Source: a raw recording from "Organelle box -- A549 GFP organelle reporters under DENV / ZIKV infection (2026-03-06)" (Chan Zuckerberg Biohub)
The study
Live A549 human lung adenocarcinoma cells, each well carrying one GFP-tagged organelle marker (MAP4, TOMM70, VPS35, ATG101, ATP1B3 or PEX3), were imaged in 3D every 6 h on a spinning-disk confocal, with Dengue virus, Zika virus or no virus (two uninfected wells). The collection pairs organelle reporters with label-free phase across these conditions.

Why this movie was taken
It is one of 9 fields from the Zika well with this marker; 9 Dengue fields and 18 uninfected fields share its layout and contrast. It was not chosen for what it shows. Left: GFP-tagged ATP1B3, a plasma membrane marker, as a maximum projection that may not span the whole cell depth, reduced in size, gamma 0.7, brightest parts possibly saturated. Right: one plane of phase reconstructed from brightfield. Scale 0.353 µm per pixel. Four frames, at 0, 6, 12 and 18 h after the first; filming began a few hours after virus was added, exact delay and dose not given. No channel reports which cells are infected. Bleaching, drift and focus are uncorrected; cells can move, divide or detach unseen between frames. Fields of one well may overlap and are not independent replicates.

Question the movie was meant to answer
In a well given Zika virus, do the distribution and brightness of ATP1B3-GFP, and the shape, number and arrangement of the cells, change over 18 h, and how does this compare with uninfected wells?

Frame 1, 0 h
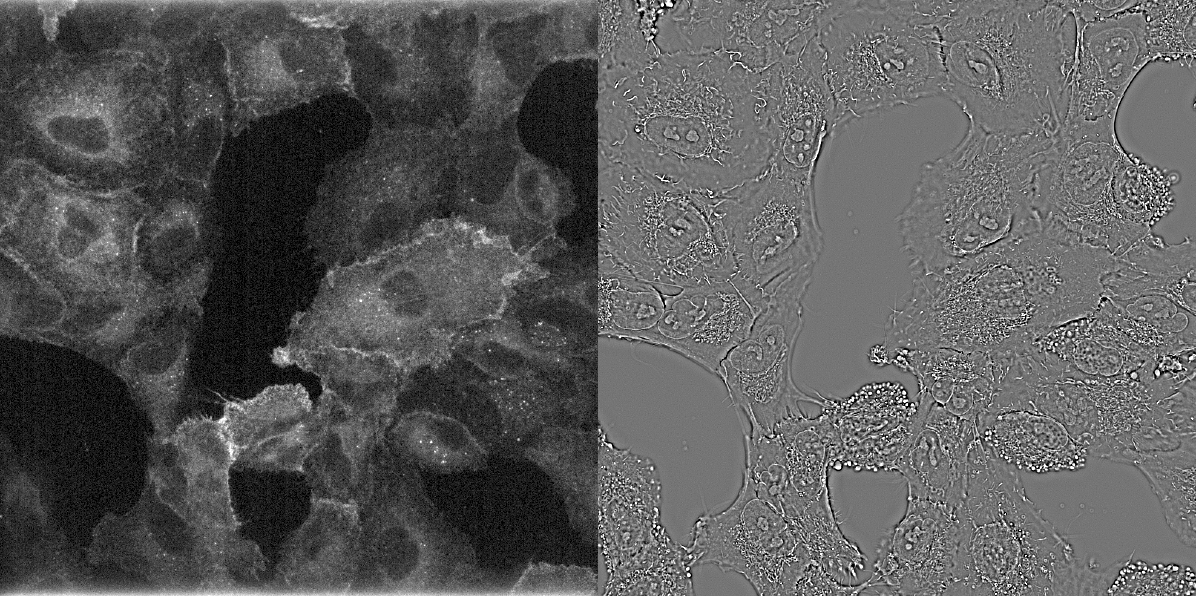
These A549 cells, derived from human lung epithelium, form a flat, incomplete sheet. ATP1B3 is the β3 subunit of the Na⁺/K⁺-ATPase; in other work, β subunits help the catalytic α subunit fold, leave the ER and reach the plasma membrane, where the pump exports three Na⁺ for two K⁺. The tag therefore reports where the subunit sits, not pump activity. Zika virus replicates on remodelled ER, so infection could disturb the subunit's synthesis and delivery, and later cell volume, adhesion and survival.

For now the sheet looks largely healthy. Most cells are well spread around open gaps, with clear nuclei and nucleoli in phase. ATP1B3-GFP outlines contacts and ruffled free edges, and one cell extends fine protrusions into a gap. Signal over the cell bodies is expected from upper and lower membrane in a projection. Nuclei are dim, while perinuclear haze and puncta probably mark ER/Golgi and endosomal or lysosomal pools. Expression varies greatly between neighbours.

A few compact cells are packed with refractile granules, perhaps lipid droplets or vesicles, or a sign of stress. With virus added only hours ago and no infection marker, none of this can be assigned to Zika; this is an early reference, not a pre-infection baseline.

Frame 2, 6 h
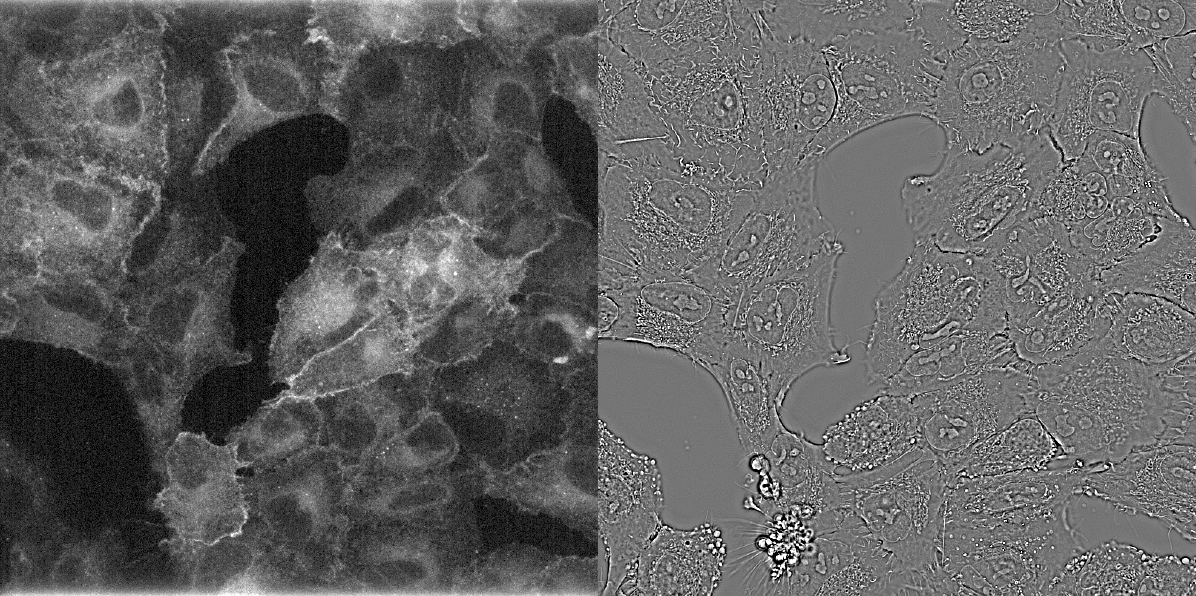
The sheet stays adherent and keeps rearranging: cells have spread or moved into the open spaces, closing the small lower gap almost completely and narrowing the central one, so cell-free area falls from about 16% to 10% of the field. ATP1B3-GFP still lines contacts and free edges, so the pump subunit shows no wholesale loss from the surface. Uninfected sheets close their gaps over the same hours, so this spreading is ordinary A549 behaviour.

Where one large bright cell lay, several bright neighbours now meet along sharp contacts. They could include its daughters, but division was not caught and migration could produce the same grouping. Their diffuse patches beside the nuclei probably reflect Golgi/ER cargo or thicker cell bodies; uninfected cells show similar broad haze at this time, so nothing here yet points to virus-remodelled ER.

Beside the lower-left gap, where a dim spread cell lay at 0 h, one cell has apparently collapsed into refractile blebs with fine radiating fibres, probably retraction fibres. This suggests apoptosis-like death, though the mass lacks a matching bright GFP signal and may lie outside the projection. Granule-rich cells remain attached nearby, so granularity did not mean imminent death. A single dying cell cannot be attributed to Zika.

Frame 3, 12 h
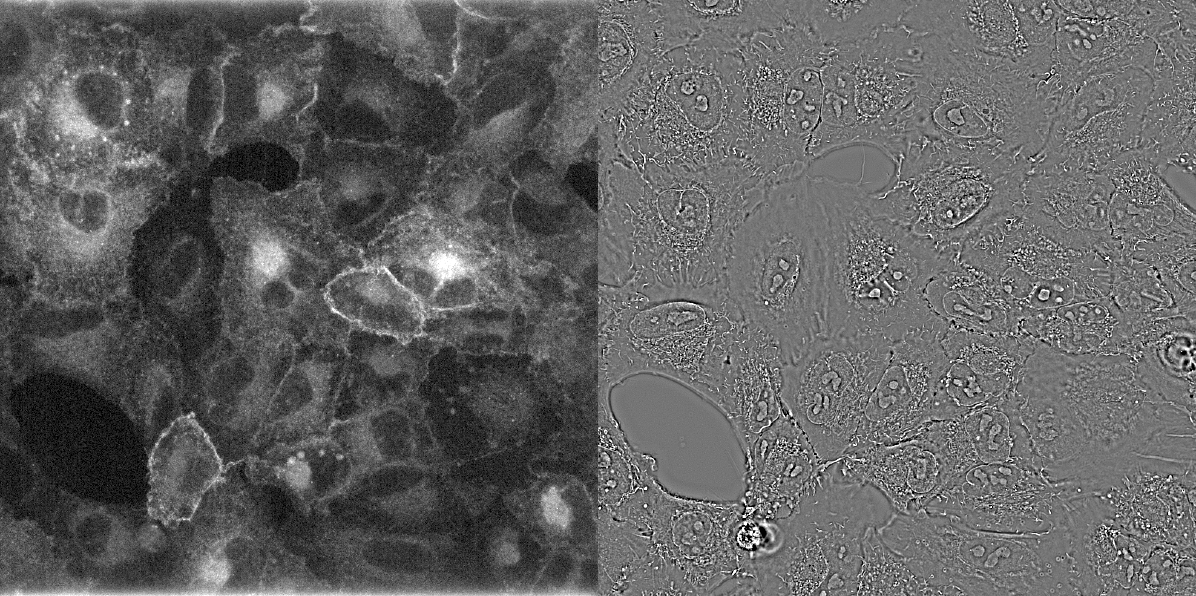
ATP1B3-GFP now gathers in compact patches beside the nuclei of several cells, and some of those nuclei look displaced or indented by the patch. The clearest cases are in the centre, right of centre, and near the lower edge and lower-right corner; cells at upper left and lower centre also carry larger puncta. Patches that stand out on all sides have risen about threefold since 6 h, from 4 to 12 by one fixed criterion, which also catches a few contact corners. This makes an internal pool more likely than the cell-body thickness suggested at 6 h: Golgi/ER cargo, or endosomes and lysosomes.

Uninfected cells at this time also hold juxtanuclear signal and some curved nuclei, but mostly as broad haze grading into the cytoplasm, with only 1 to 5 such patches per field in the four fields compared. Another field of the Zika well has 13. In other work, Zika concentrates remodelled ER beside the nucleus [PMC10754076], so infection fits, but without an infection marker it is unproven.

Surface delivery has not failed outright, since two cells keep sharply outlined edges, although the bright cluster's long contacts have mostly gone, perhaps through rearrangement.

The sheet still migrates and spreads: a broad, thin, weakly expressing cell and its brighter neighbour now occupy most of the central gap. Only a small refractile remnant remains near the former blebbed mass, so most of it probably detached. A rounded cell at the right margin may be dividing or dying.

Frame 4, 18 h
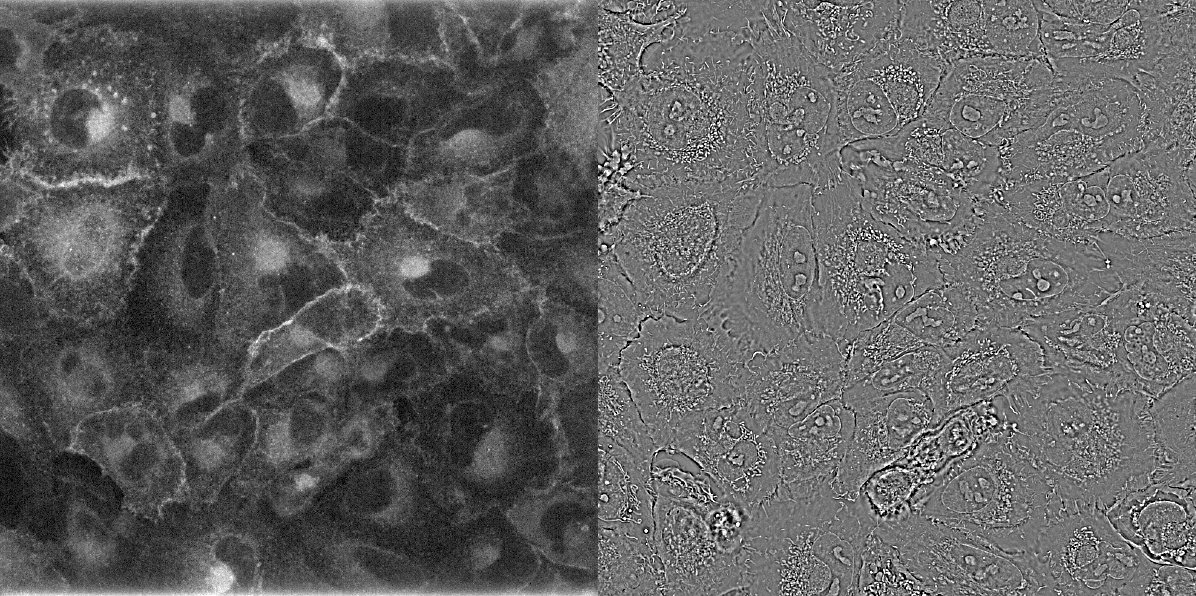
More cells now hold ATP1B3-GFP in a compact patch pressed against a dim, often kidney-shaped nucleus, clearly at upper left and in the right-centre cell, whose broad bright patch has become smaller and sharper. By the same criterion, isolated patches rise from 12 to 20, and another field of the Zika well also reaches 20; four uninfected fields have 3 to 6, most of their cells keeping broader perinuclear haze. In other work, Zika gathers ER into such a juxtanuclear mass [PMC10754076], so the pump subunit may be retained in remodelled ER. The comparison favours a link with the infected well but does not prove it: a Golgi or recycling pool could look similar, and indented nuclei also occur in uninfected cells.

Surface delivery or retention persists: the bright outlined cell has elongated but kept its rim, and the two upper-left cells share a strong contact. Contact loss at 12 h was therefore not a lasting trend.

Cells have spread to close the upper gap and most of the lower-left one. Against this, a beaded, refractile cell or pair has appeared at lower centre. It lies where a cell with a compact patch and large puncta sat at 12 h and still contains a bright patch within about 4 µm of that position, so a patch-bearing cell has probably retracted. With compact cells at lower right and a blebbed mass at the left margin, this suggests stress or early death. The rounded right-margin cell is gone, its fate unseen.

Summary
ATP1B3, the Na⁺/K⁺-ATPase β3 subunit, normally travels from the ER through the Golgi to the plasma membrane, so its tag reports location and trafficking, not pump activity. At 0 h it outlined contacts and ruffled edges, with perinuclear haze and puncta, in a gapped A549 sheet. By 6 h the cells were spreading into the gaps and bright neighbours met along sharp contacts, while one cell had collapsed into blebs, probably dying. At 12 h the subunit had gathered beside several nuclei as a broad central cell covered most of the open space. By 18 h more cells held a compact patch, often against an indented nucleus, yet several kept labelled edges and contacts, so the surface pool was not wholly lost. The sheet was nearly continuous, although a few refractile or compact cells, one probably a former patch-bearing cell, suggested stress. Uninfected cells showed mostly broader haze and far fewer such patches. Zika-remodelled ER is a plausible cause; Golgi or endosomal accumulation is the main alternative.

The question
Yes for change over time, and partly for the comparison. ATP1B3-GFP shifts from mainly surface signal with diffuse haze (0 and 6 h) towards compact juxtanuclear patches (12 and 18 h), while many edges persist. Isolated patches, by a fixed criterion that also catches a few contact corners, number 3, 4, 12 and 20 over time here and 9, 4, 13 and 20 in a second field of the same well. Four fields from two uninfected wells have 0–7 at every time and 3–6 at 18 h. Patches were not counted per cell. Mean brightness of cell-covered area rises about 20% by 6 h, then falls to about 10% above the start; from 6 to 18 h it falls in both Zika fields and rises in all four uninfected ones, though bleaching, focus and projection depth are uncorrected. Gaps close in every field (here 16% to under 1% of the area), so spreading is not a Zika effect. Cell number may rise, but counts and divisions were not established. Death is limited: one blebbed mass at 6 h, another at the left margin and a few compact cells at 18 h. The patch difference rests on one Zika well and has no infection marker, so a well effect is not excluded.

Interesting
1. Patches and nuclear shape often change together: at 12 and 18 h many nuclei curve around the ATP1B3 pool. An expanding compartment may press on the nucleus, but some uninfected nuclei curve around broader haze too, so curvature alone is not a sign of infection. I am confident that compact patches are commoner in this well, not of the cause or the compartment's identity. Stain dsRNA or NS3 with ER, Golgi and endosomal markers in infected and uninfected cells.

2. Some cells, such as the upper-left and right-centre ones at 18 h, hold both a patch and labelled edges. Export may be only partly impaired, or old surface protein may outlast a block. In alveolar epithelial cells, high CO₂ retains the β subunit in the ER and lowers surface pump [PMC7073107], so stress alone could act this way. The coexistence is fairly clear; its mechanism is open. Pulse-label a HaloTag-ATP1B3 and combine with surface biotinylation and Endo H digestion.

3. Compact, granule-packed cells were conspicuous at 0 h, but scarce by 12 h with little visible death. Uninfected fields contain them too, and in one they persist to at least 12 h, so granularity is neither Zika-specific nor a reliable sign of imminent death. They may have recovered and flattened, but confidence is low because identities were not followed and cells could detach unseen. Image every 10 minutes with lipid-droplet, lysosome and death dyes.

